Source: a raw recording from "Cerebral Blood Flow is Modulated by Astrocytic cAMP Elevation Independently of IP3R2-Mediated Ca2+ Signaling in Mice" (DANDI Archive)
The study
Astrocytes wrap the brain's blood vessels. The authors ask whether raising astrocyte cAMP changes vessel diameter, and whether this needs calcium release through the IP3 receptor type 2. bPAC, a bacterial enzyme that makes cAMP under blue light, was expressed in mouse cortical astrocytes by AAV.

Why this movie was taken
It is one of several recordings of bPAC and control mice given the same 25 ms blue-light pulse. This is a control: a female C57BL/6j, about 10 weeks, under ketamine-xylazine; what control virus it had, if any, is not stated. Somatosensory cortex is seen from above with a one-photon macroscope. Albumin-mScarlet labels blood plasma, so surface vessels are bright. Left: fluorescence. Right: smoothed change from the first 18 s, black -5% to white +5%, grey none. Bright lines along both walls mean widening, dark lines narrowing, one of each movement. The excerpt runs 0 to 119.2 s, 0.8 s per frame (4 raw frames averaged). The pulse is expected at about 19 s but is not stored or clearly visible. Small sideways shifts were corrected and broad brightness changes divided out; slow, even vessel brightening can come from background bleaching. Scale not recorded; the view may be rotated or mirrored.

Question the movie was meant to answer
What, if anything, happens to surface vessel diameter in a control mouse around the blue-light pulse?

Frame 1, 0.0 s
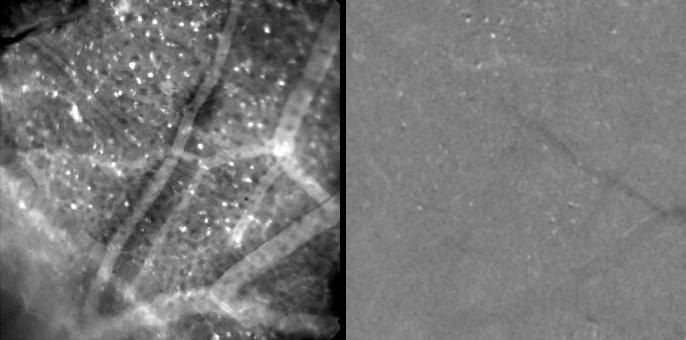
The surface vessels of somatosensory cortex are at rest here, filled with albumin-mScarlet plasma. Several wide trunks, a branching junction and thinner side branches lie over a mottled bed of small vessels. Bright puncta are scattered between them, perhaps vessels turning into the cortex or cells that have taken up albumin. Pial arteries set their diameter through smooth muscle, which balances myogenic tone against dilating signals from neurons, endothelium and astrocyte endfeet; veins have little muscle and change more passively. The long, even vessel that crosses fainter branches is possibly an artery, but plasma label alone cannot prove it.

The wider study tests whether astrocyte cAMP, raised by bPAC, changes vessel calibre. This mouse is a control, so the coming pulse should make no bPAC-driven cAMP, and any change would have to come from light itself, anaesthesia or spontaneous vasomotion.

At this moment calibre sits close to its own baseline average, since the map is nearly uniform grey and no trunk has matched lines along both walls. A single bright line on one wall of the large lower vessel suggests slight movement. One diagonal band is faintly darker and follows none of the bright trunks; it is perhaps a dim overlying or deeper vessel carrying slightly less plasma signal than average.

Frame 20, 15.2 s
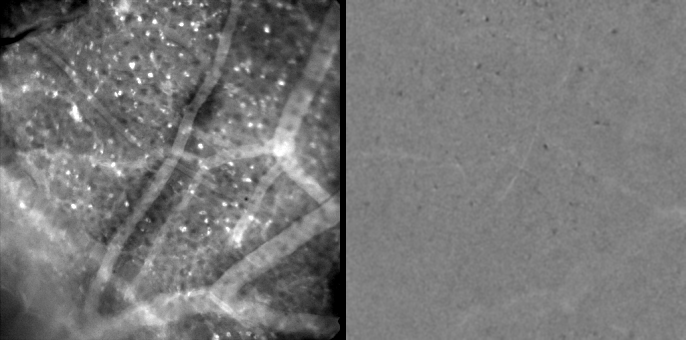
The vessels are still in their resting state before the expected pulse, and no trunk shows a lasting change in calibre. They do fluctuate: around 2.4 to 3.2 s the long vessel and the large lower vessel narrow slightly together, by roughly 1 to 2% of their width, with faint dark lines on the walls that face each other, and both recover by about 4.8 s. Two separate vessels dipping at the same moment suggests a shared drive, such as vasomotion or a passing change in blood pressure, although the change is only a small fraction of a pixel and near the noise. By 12.8 to 15.2 s one wall of the long vessel is faintly brighter, without a persistent partner on the opposite wall, and the large lower vessel shows only short, faint lines that come and go.

The dim diagonal band loses its dark contrast within about 3 s and then stays near its average, faintly lighter at times. That is too quick for a slow drift of the plasma label, so it is probably a small vessel whose plasma content or calibre fluctuates. These spontaneous changes set the level that a light-evoked response would need to exceed, on both walls, and for longer than a few seconds.

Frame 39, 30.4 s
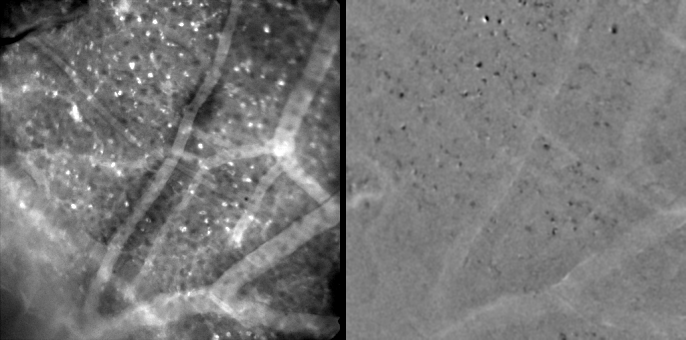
Several thin vessels brighten briefly while the wide trunks hold their calibre. The diagonal band, a thin oblique branch that passes the long vessel and ends at the large lower vessel, begins to brighten by 17.6 s, before the expected pulse, peaks near 19.2 s at not quite 1% above baseline, and is back near baseline by 20.8 s; a weaker return follows from 25.6 s. A second group then lights up almost together: the thin transverse branch, a narrow strand running along the lower trunk and out of its junction, and fine branches elsewhere, all strongest at about 22.4 s, 3 s after the expected pulse. The transverse branch is fading after 26 s and the strand by 30.4 s. Vessels this narrow would merge both walls into one line if they widened, so brief arteriolar dilation is plausible, but a passing change in plasma and red-cell content is equally possible.

The oblique branch acted before the pulse, and thin vessels in other control recordings flicker before as well as after it, which favours spontaneous fluctuation. The shared timing at 22.4 s keeps a light contribution open: in naive mice, strong blue light alone relaxes arteriolar muscle (PMC5290324), although trains far longer than this pulse were used there.

The trunks become evenly lighter across their width without paired wall lines, which fits background bleaching; their width stays within about 1% of rest.

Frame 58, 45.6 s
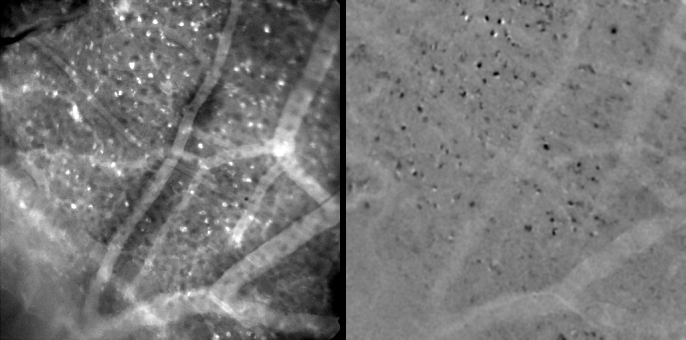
No trunk dilates or constricts lastingly over the 26 s or so after the expected pulse, as expected without bPAC-driven cAMP. Small fluctuations continue. One wall of the large lower vessel is bright near the junction at 32.8 s and dark further along at 38.4 s; at 43.2 to 44.8 s it is bright in short patches, and this time both the large lower vessel and the long vessel widen by about 1.5 to 2.5% for roughly 4 s. Both walls of the long vessel move slightly outward while the tissue between the vessels stays put, so a sideways slide of the cortex does not explain it. Brief vasomotion or a passing rise in pressure is likelier, and its timing, about 25 s after the pulse, gives no reason to link it to the light. The bright streak leaving the junction at 35.2 s lies inside the outline of the trunk and could be a plasma-rich layer where two streams merge, or a narrow vessel overlying it.

The oblique branch stays weakly bright to about 35 s and then falls slightly below its baseline by 41.6 s, so the earlier brightening has not built into a sustained dilation. The trunks keep lightening evenly, while many puncta darken. That fits bleaching of static label while flow renews plasma, making trapped or cell-held albumin likelier than perfused vessels for those puncta.

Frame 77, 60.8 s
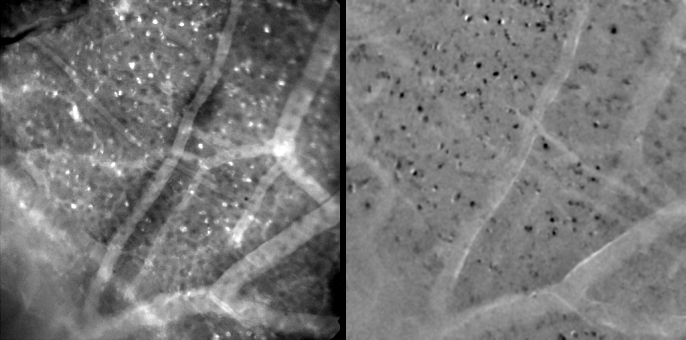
Two surface vessels widen slightly together, about 40 s after the expected pulse. Until 52.8 s calibre stays near baseline, with one wall of the large lower vessel briefly dark at 48.0 to 50.4 s. That same wall turns bright near the junction at 56.0 s, and the line lengthens through 60.8 s, when the vessel is about 2% wider than at rest. By then the long vessel has a nearly continuous bright wall, with hints of both walls in its upper part, and is about 3 to 4% wider. Over the same period the oblique branch, which had been slightly below its baseline until about 51 s, brightens again.

The clearest bright walls of the two larger vessels face each other, yet their opposite walls do not move inward and the tissue and puncta around them do not shift, so a slide of the cortex fits poorly. Another wide trunk and the short branch beside it do not join in, which argues against a change of focus over the whole field, although a local tilt in depth is not excluded. A brief relaxation of arterial muscle or passive distension by a pressure change is plausible; the vessel types remain unproven. The late onset without bPAC favours spontaneous vasomotion or a change in anaesthetic state, though one trial cannot exclude a delayed light effect.

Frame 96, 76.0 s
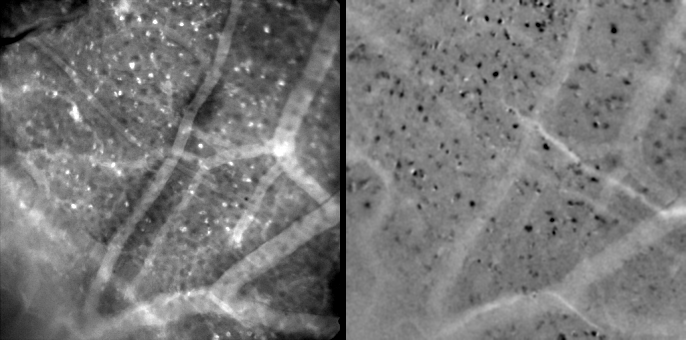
The oblique branch now carries its strongest and longest flare so far, while the widening of the two larger vessels reverses within a few seconds. The branch's plasma signal reaches the large lower vessel clearly by 63.2 s, peaks around 70 s at about 2% above baseline and is easing by 76.0 s. It is the same branch that brightened briefly before the expected pulse. An arteriole relaxing its smooth muscle over several seconds would do this, its walls too close to resolve. But a bright streak within the outline of the large vessel, where the branch meets it, rises and falls in step with it. If the branch is a venule draining there, a plasma-rich, cell-poor stream would brighten both without any widening; the streak crosses the lumen obliquely rather than hugging one wall, so it could also be the same thin vessel passing over or under.

The larger vessels are widest at about 61.6 s and near baseline by 67 s. The upper part of the long vessel then narrows by about 2% near 69 s and widens again around 73.6 s, which matches the faint dark, then bright, wall segments there. The strand beside the lower junction brightens, fades and brightens again by 76.0 s. Such reversible, repeated changes, over 40 s after the expected pulse, suit spontaneous vasomotion or flow redistribution better than a direct light response.

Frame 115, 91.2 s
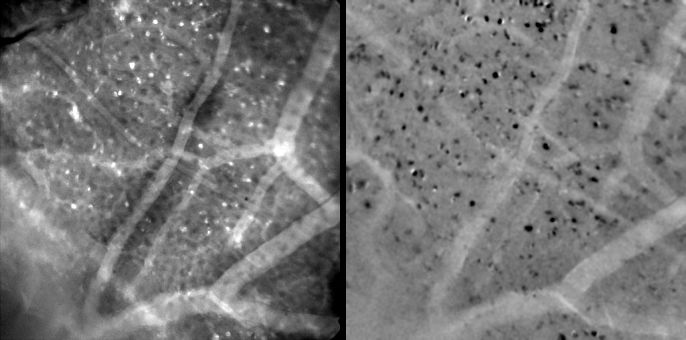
The oblique branch gives up its large signal within a few seconds, so that episode was transient. It weakens at 78.4 s and is almost at background by 80.8 to 83.2 s; it returns along its length at about half strength at 86.4 to 89.6 s, brightest in its upper part, then eases. The streak in the large vessel at their meeting point fades and returns alongside it. This shared timing fits a venule delivering plasma-rich blood, but it would be the same if the streak is simply the branch continuing across the large vessel, so dilation of the branch remains possible.

The strand beside the lower junction is bright at 80.8 s, falls by more than half at 83.2 s and is bright again by 88.8 to 91.2 s. Such irregular cycling fits vasomotion or shifting red-cell content better than a lasting response.

The trunks grow evenly lighter across their width without lasting paired wall lines, so no sustained dilation is evident about 72 s after the expected pulse. Their apparent width has crept up by 1 to 2%, which the slow bleaching of the background could produce by itself.

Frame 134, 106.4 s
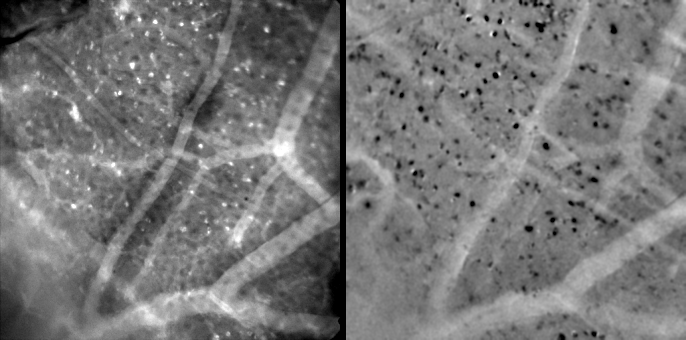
The wide trunks show no sustained calibre change about 87 s after the expected pulse. They stay evenly lighter across their width, while the long vessel shows only short, one-sided bright wall segments, clearest in its upper part at 106.4 s. A thin dark line at the far end of the large lower vessel, where it meets or crosses the branching trunk, is seen again from 93.6 s and is strongest near 101.6 s. It lies on the vessel's near wall and darkens when the vessel is at its narrower moments, so it probably marks the narrow phase of the same small fluctuations rather than a lasting constriction.

The strand beside the lower junction is bright at 91.2 to 94.4 s, loses about a third of its contrast at 96.0 s, is bright again at 99.2 s, dips at 101.6 s, rebounds at 102.4 s and is moderate to 106.4 s. It never disappears. Swings this quick and confined would suit a shifting plasma-rich layer between merging streams, though vasomotion or slight tissue motion could contribute.

The oblique branch stays well below its strongest level, with one weak rise near 100.8 s shared by the streak where it meets the large vessel. Nothing here resembles a delayed, sustained light response.

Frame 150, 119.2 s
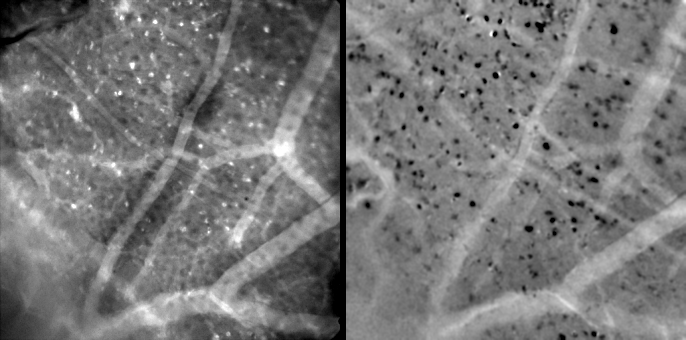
The oblique branch flares again, about 90 s after the expected pulse, and the two larger vessels then widen briefly together. The branch brightens by 108.8 s with the streak where it meets the large vessel, is strongest at 112.0 s, and has dropped to roughly half by 113.6 s, while the streak has almost vanished by 115.2 s. The repeated pairing fits a venule releasing plasma-rich blood, or one thin vessel continuing across the larger one; brief dilation remains possible.

The large lower vessel and the long vessel next show bright facing walls, strongest at 115.2 s, when both are about 4 to 5% wider than at rest, the largest widening of the recording; the lower trunk beyond the junction widens with them. The episode lasts about 4 to 5 s, and by 119.2 s the lines are nearly gone. The opposite walls do not move inward and the tissue between does not shift, so a sideways slide is unlikely; a local tilt in depth is not excluded. Vessels that widen in step and recover within seconds suggest spontaneous vasomotion or a passing pressure rise. In awake mice arterial muscle drives such oscillations at around 0.1 Hz (PMC12096159).

This control therefore shows intermittent plasma and calibre fluctuations, some preceding the pulse, but no clear light-evoked dilation or constriction; one trial cannot exclude a subtle effect.

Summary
Surface vessels carry albumin-labelled plasma. Arterial smooth muscle sets calibre by balancing myogenic tone against dilating signals from neurons, endothelium and astrocytes, while veins follow more passively. From 0 to 18 s the wide vessels rested near baseline, apart from a slight joint narrowing at about 3 s. A thin oblique branch brightened from 17.6 s, before the expected pulse, peaked near 19.2 s and faded by 20.8 s; other thin vessels brightened together at about 22.4 s. The wide trunks held their calibre then. The long vessel and the large lower vessel later widened together for about 3 to 6 s at a time: by about 1.5 to 2.5% near 44 s, 2 to 4% near 61 s and 4 to 5% near 115 s. The oblique branch flared again with its strongest signal near 70 s, faded by 80.8 s, returned weakly near 88 s and flared once more at 108.8 to 112 s, each time with a streak where it meets the large vessel. A narrow strand at the lower junction waxed and waned irregularly. Meanwhile the trunks lightened evenly and about half of the puncta darkened, probably because static label bleached while flow renewed plasma.

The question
No sustained dilation or constriction of the wide surface vessels followed the expected pulse. The movie answers this partly: clearly against a large, lasting response in the trunks, poorly for small or brief ones. From 22 to 36 s the widths of the two larger vessels stayed within about 1% of rest on average. The clear widenings came 25 s or more after the pulse, lasted only seconds and recurred, as spontaneous vasomotion or pressure changes would. The tissue around the vessels did not slide with them, so motion is an unlikely cause, though a local depth change is possible. A slow rise in apparent width of 1 to 3.5% in some trunks cannot be separated from background bleaching. Thin vessels did change around 22.4 s, but the oblique branch had done so at 17.6 s, and their calibre cannot be resolved. Blue light alone can dilate arterioles in naive mice, given enough energy (PMC5290324), so a small effect is not excluded. Pulse timing is inferred, vessel types are unproven and this is one trial.

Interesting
1. The long vessel, the large lower vessel and the lower trunk fluctuate in width together (strongest at 61 and 115 s), while another wide trunk joins only weakly. Shared arterial vasomotion or a pressure wave could drive them. Confidence is moderate that calibre changes, low for the cause. Blood pressure and breathing records, with two-photon diameters at fixed depth, would test it.

2. The oblique branch and the streak where it meets the large vessel brightened together repeatedly (17.6 to 19.2 s, 70 s, 88 s, 112 s). A venule could be releasing plasma-rich, cell-poor blood, or one thin vessel could be crossing the larger one. Confidence is low to moderate. Labelled red cells with line scans would give flow direction, haematocrit and diameter.

3. The junction strand weakened and recovered within seconds, for example losing more than half of its contrast at 83.2 s, while growing brighter overall. Two merging streams may shift their boundary as their relative flows change. Confidence is low to moderate, since slight motion could contribute. Fast imaging of red-cell velocity in both inlets would test it.

4. Many puncta darkened progressively from about 20 to 119.2 s while vessel lumens lightened. They may be cells, perhaps perivascular macrophages, that have taken up albumin and hold a bleachable pool. Confidence is moderate for static label and low for cell type. Varying the illumination would test bleaching, and CD206 staining the identity.

